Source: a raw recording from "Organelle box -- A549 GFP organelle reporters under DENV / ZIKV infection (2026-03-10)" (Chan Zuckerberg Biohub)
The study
Live A549 human lung adenocarcinoma cells, each well carrying one GFP-tagged organelle marker, were imaged in 3D every 6 h on a spinning-disk confocal. There were two uninfected wells, one Dengue-infected and one Zika-infected well per marker. The collection lets organelle reporters and label-free phase be compared across these conditions.

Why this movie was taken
It is one of 16 fields from Dengue well C3 with the ACTB marker, and was not chosen for what it shows. Left: GFP-tagged ACTB, marking the actin cytoskeleton, as a maximum projection that may not span the cells' whole depth (gamma 0.7; the brightest parts can saturate). Right: label-free phase, one plane, reconstructed from brightfield. There are only 4 frames, at 0, 6, 12 and 18 h after the first; filming began a few hours after virus was added, and the dose is not given. Scale 0.353 µm per pixel. No channel reports which cells are infected. Cells can move, divide or detach unseen between frames. Bleaching, drift and focus were not corrected. Fields of one well may overlap and are not independent replicates.

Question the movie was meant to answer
What, if anything, changes in the GFP-ACTB signal, cell shape and cell number over 18 h in a Dengue-exposed well, and does it differ from uninfected and Zika wells?

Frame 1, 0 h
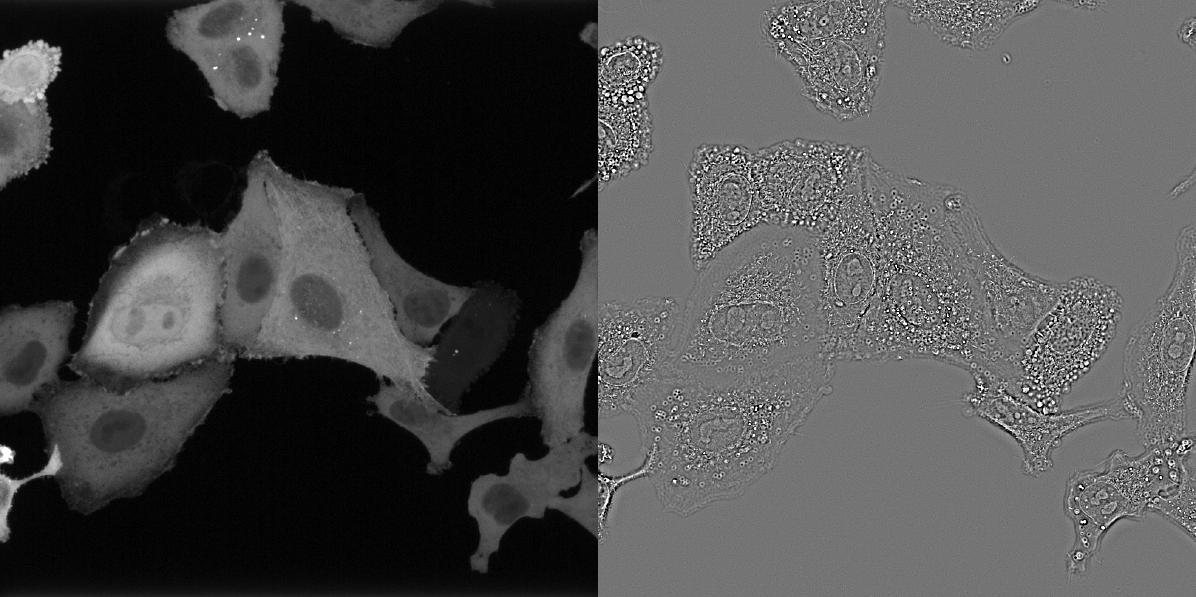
These A549 lung cancer cells constantly exchange actin between soluble monomers and filaments, which support the cortex, push out protrusions, anchor the cell and, at division, form the contractile ring. GFP-ACTB reports both pools, so a diffuse glow is largely monomer plus unresolved mesh. Dengue enters by endocytosis and copies its RNA on remodelled ER membranes. Other work links flavivirus infection to actin rearrangement, and the later frames can test whether shape, adhesion or cell number changes here.

A few hours after virus addition, most cells are spread and attached, in a small island with open substrate around it. GFP-ACTB fills the cytoplasm and is weaker in most nuclei, as expected because actin is exported from the nucleus. Filament-rich structures show mainly as short spikes and small ruffles along free edges and cell contacts; thick stress fibres are scarce. One very bright cell also has strong signal over its nucleus, with two nucleoli standing out dark, probably reflecting high expression, though cytoplasm above and below adds to the projection. Two granular cells beside it in phase have almost no GFP, so expression varies before any change can be assessed. A few cells are compact, with knobbly margins or bright puncta, but nothing identifies them as infected.

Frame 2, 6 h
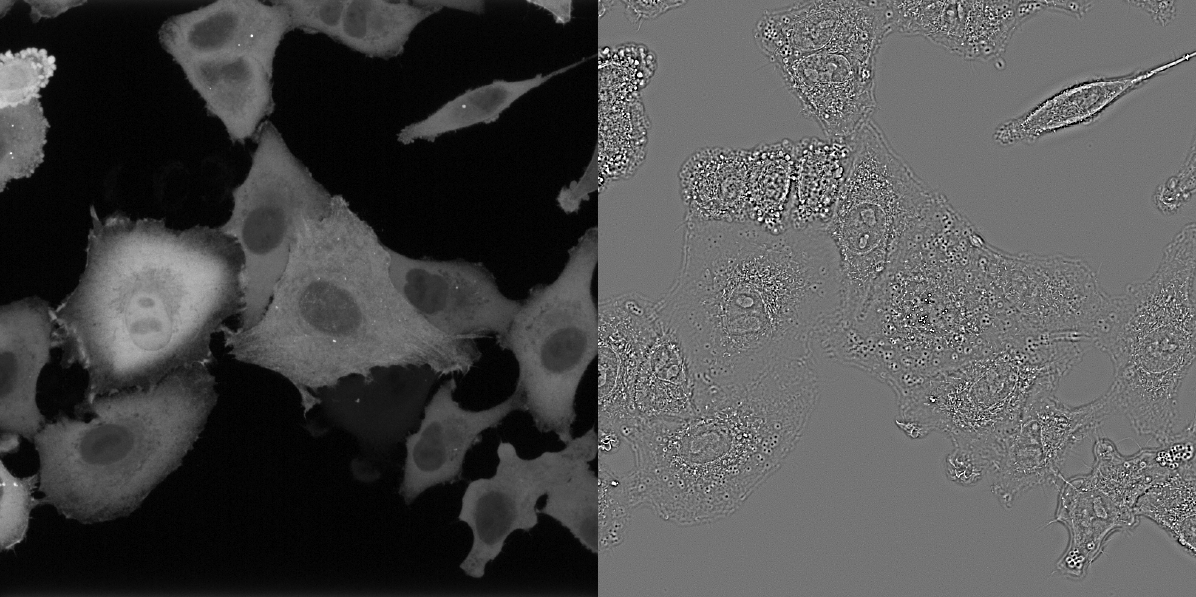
Over these 6 h the cells crawl and trade places, and one has probably divided, so actin is still driving protrusion and adhesion with no sign of cytoskeletal collapse. The large central cell has given up its upper corner and splayed its lower edge. Its fine GFP-ACTB bundles, which at 0 h ran into the upper corner and one lower corner, now run into both lower corners, probably contractile filaments re-aimed as the adhesions under tension changed. Its left neighbour occupies the vacated space and reaches the cell above; its right neighbour has spread outward to meet the next cell. A spindle-shaped cell has appeared in open substrate, most likely by migration.

The two low-GFP granular cells are now three, with three dark nuclei outlined by faint GFP: one cell has been replaced by two thick ones meeting along a straight seam, most likely daughters still respreading after an unseen mitosis. Another GFP-poor cell, visible only in phase, now fills the gap between the very bright cell and its left neighbour, probably by migration.

The dim oval cell, compact and knobbly at 0 h, now appears to be the flatter one beside the central cell's lower edge, so compaction can be reversible and need not mean infection or death. No loss of cells is obvious. Ordinary A549 motility and growth could explain all this.

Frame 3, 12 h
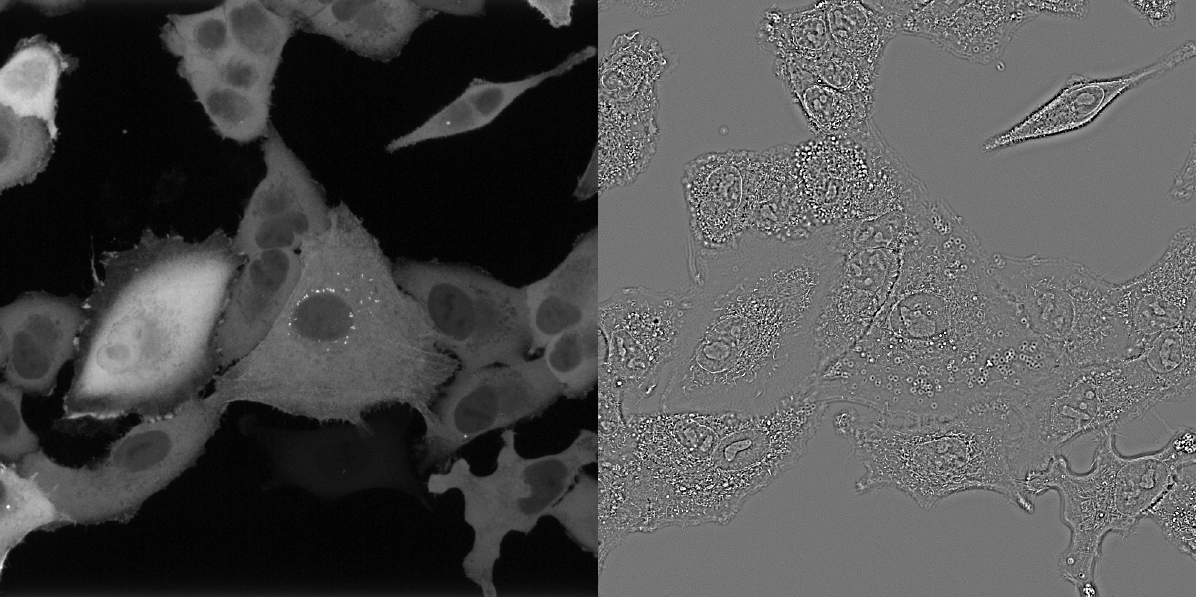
Over these 6 h the cells probably kept dividing as well as moving. The central cell's left neighbour, which had one nucleus, is now two abutting cells, the upper with a nucleus split into several lobes, which could mean imperfect chromosome segregation; a single nucleus at the right edge has become a pair, and the cluster above shows four nuclei instead of two. Mitosis fell between frames, so neighbours moving in cannot be excluded.

The very bright cell keeps its thick body and thin rim but lengthens: the body's bright area is nearly unchanged (about 1,400 µm²), so it has been reshaped, with no clear contraction. Strong actin lines its lower edge, probably a ruffle or retracting margin, where it has parted from its neighbour and the GFP-poor cell has moved into the gap.

The central cell now has a ring of GFP-ACTB puncta around its nucleus, about 26 against about 6 before. Phase vesicles, already plentiful, now lie in clusters farther out. Actin patches on endosomes or reporter aggregates are possible; one cell cannot tie them to Dengue replication.

The knobbly bright cell at the left edge has smoothed and put out a thin lamella, so cortical blebbing there has given way to protrusion. Of the three low-GFP cells, the middle one has flattened while one remains thick. No widespread actin collapse or cell loss is evident.

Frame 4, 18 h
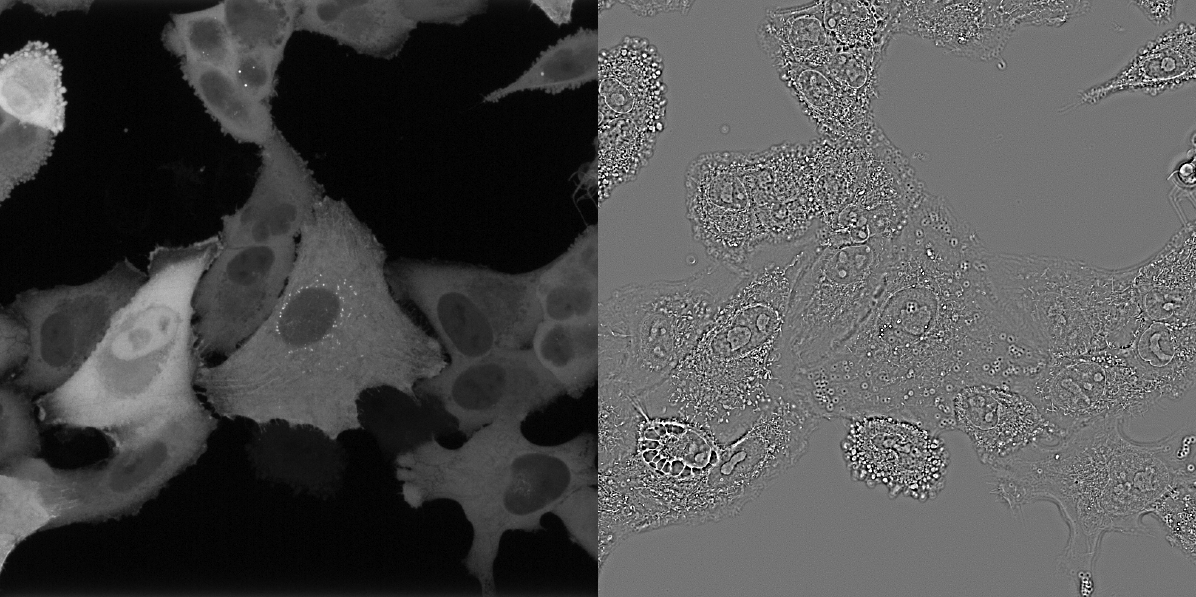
Between 12 and 18 h one cell develops a severe cytopathic change while the rest keep remodelling and probably dividing. The GFP-poor cell in the gap at lower left has filled with large vacuoles, roughly 3-4 µm across, packed in a ring around a nucleus that still shows nucleoli. They lie inside the cell, so this is vacuolation, and dying by blebbing is the weaker reading. In Zika-infected muscle cells such vacuolation comes with caspase-independent, paraptosis-like damage and swollen ER [PMC7508361]; a similar Dengue effect is possible, but nothing shows that this cell is infected, or dead.

At the right edge a cell has rounded up on GFP-ACTB-rich retraction fibres, as cells do on entering mitosis, when such fibres keep them anchored [PMC7521479]; death remains possible. Below the central cell, one flat dim cell is replaced by two smaller ones of matching low GFP, one compact and knobbly: probably division.

The very bright cell has withdrawn most of its thin rim, cutting its footprint by about a fifth, and stretched between two corners, with a ruffled upper edge, while its left neighbour fills vacated substrate. Its nucleus clearly outshines a juxtanuclear zone, probably packed with organelles that exclude actin, so some of that signal probably lies inside the nucleus. At lower right a spiky cell has spread a broad lamella.

The left-edge bright cell is knobbly again, so blebbing comes and goes. The central cell's perinuclear puncta persist. Actin architecture survives across most cells.

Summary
A549 cells use actin turnover to support the cortex, extend ruffles and spikes, pull on adhesions and divide, so GFP-ACTB follows monomer and filaments together. At 0 h, a few hours after virus was added, most cells were spread in a loose island, with diffuse reporter and few stress fibres. By 6 h they had crawled and traded neighbours, the central cell had re-aimed its fine bundles to both lower corners, and two low-GFP cells had become three. By 12 h paired nuclei stood where single ones had been at several sites, probably after unseen divisions, and puncta ringed the central cell's nucleus. The brightest cell lengthened by 12 h and withdrew its thin rim by 18 h. At 18 h one dim cell had apparently become two, a GFP-poor cell had filled with large vacuoles, and a cell at the right edge had rounded up on retraction fibres, probably for mitosis. Most cells kept intact, active actin throughout.

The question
The movie answers this partly. Median GFP-ACTB brightness in cells falls about 16% over 18 h, but uninfected fields range from a 17% fall to a 19% rise and a Zika field falls 17%, so bleaching, spreading and cell traffic suffice. No shared change in actin architecture appears, and cells do not collectively round up or detach. Nuclei counted by eye rise from about 17 to 28, through division and entry across the field edges; the area covered by cells grows from 46% to 59%, and it also grows in the three uninfected fields and one Zika field compared. The clearest candidate virus effect is vacuolation: one cell here at 18 h and two in another field of this Dengue well, with no equally clear case noticed in the three uninfected fields or the Zika field. That is three cells in one well, with infection unmarked, so it is a lead and no proof.

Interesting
1. A GFP-poor cell, unremarkable in phase at 6 and 12 h, is packed with large vacuoles around its nucleus at 18 h. Zika causes paraptosis-like vacuolation in human muscle cells [PMC7508361], so Dengue-driven ER swelling is plausible; macropinosomes or swollen endosomes would look alike. I am confident of the vacuoles, not their cause. Stain for ER, endosomes and Dengue NS3 or dsRNA, and count across all fields.

2. GFP-ACTB puncta around the central cell's nucleus rise from about 6 at 0 and 6 h to about 26 at 12 h and 36 at 18 h. They could be endosomal actin, autophagic bodies or reporter aggregates; an uninfected field also has scattered puncta, without such a ring. I am confident of the rise, not the identity. Stain for phalloidin, endosomes and LC3, with uninfected controls.

3. The left-edge bright cell is knobbly at 0 and 6 h, smooth at 12 h and knobbly at 18 h. This suggests reversible blebbing from varying cortical tension rather than committed death; confidence is moderate, given 6 h gaps. Image every minute with a caspase reporter and ROCK inhibition.

4. The brightest cell's nucleus retains GFP-ACTB, with darker nucleoli, and outshines the juxtanuclear zone most clearly at 18 h. High expression may exceed actin export, or overlying cytoplasm may contribute; confidence is low to moderate. Check single z-planes and relate the nuclear/cytoplasmic ratio to expression.

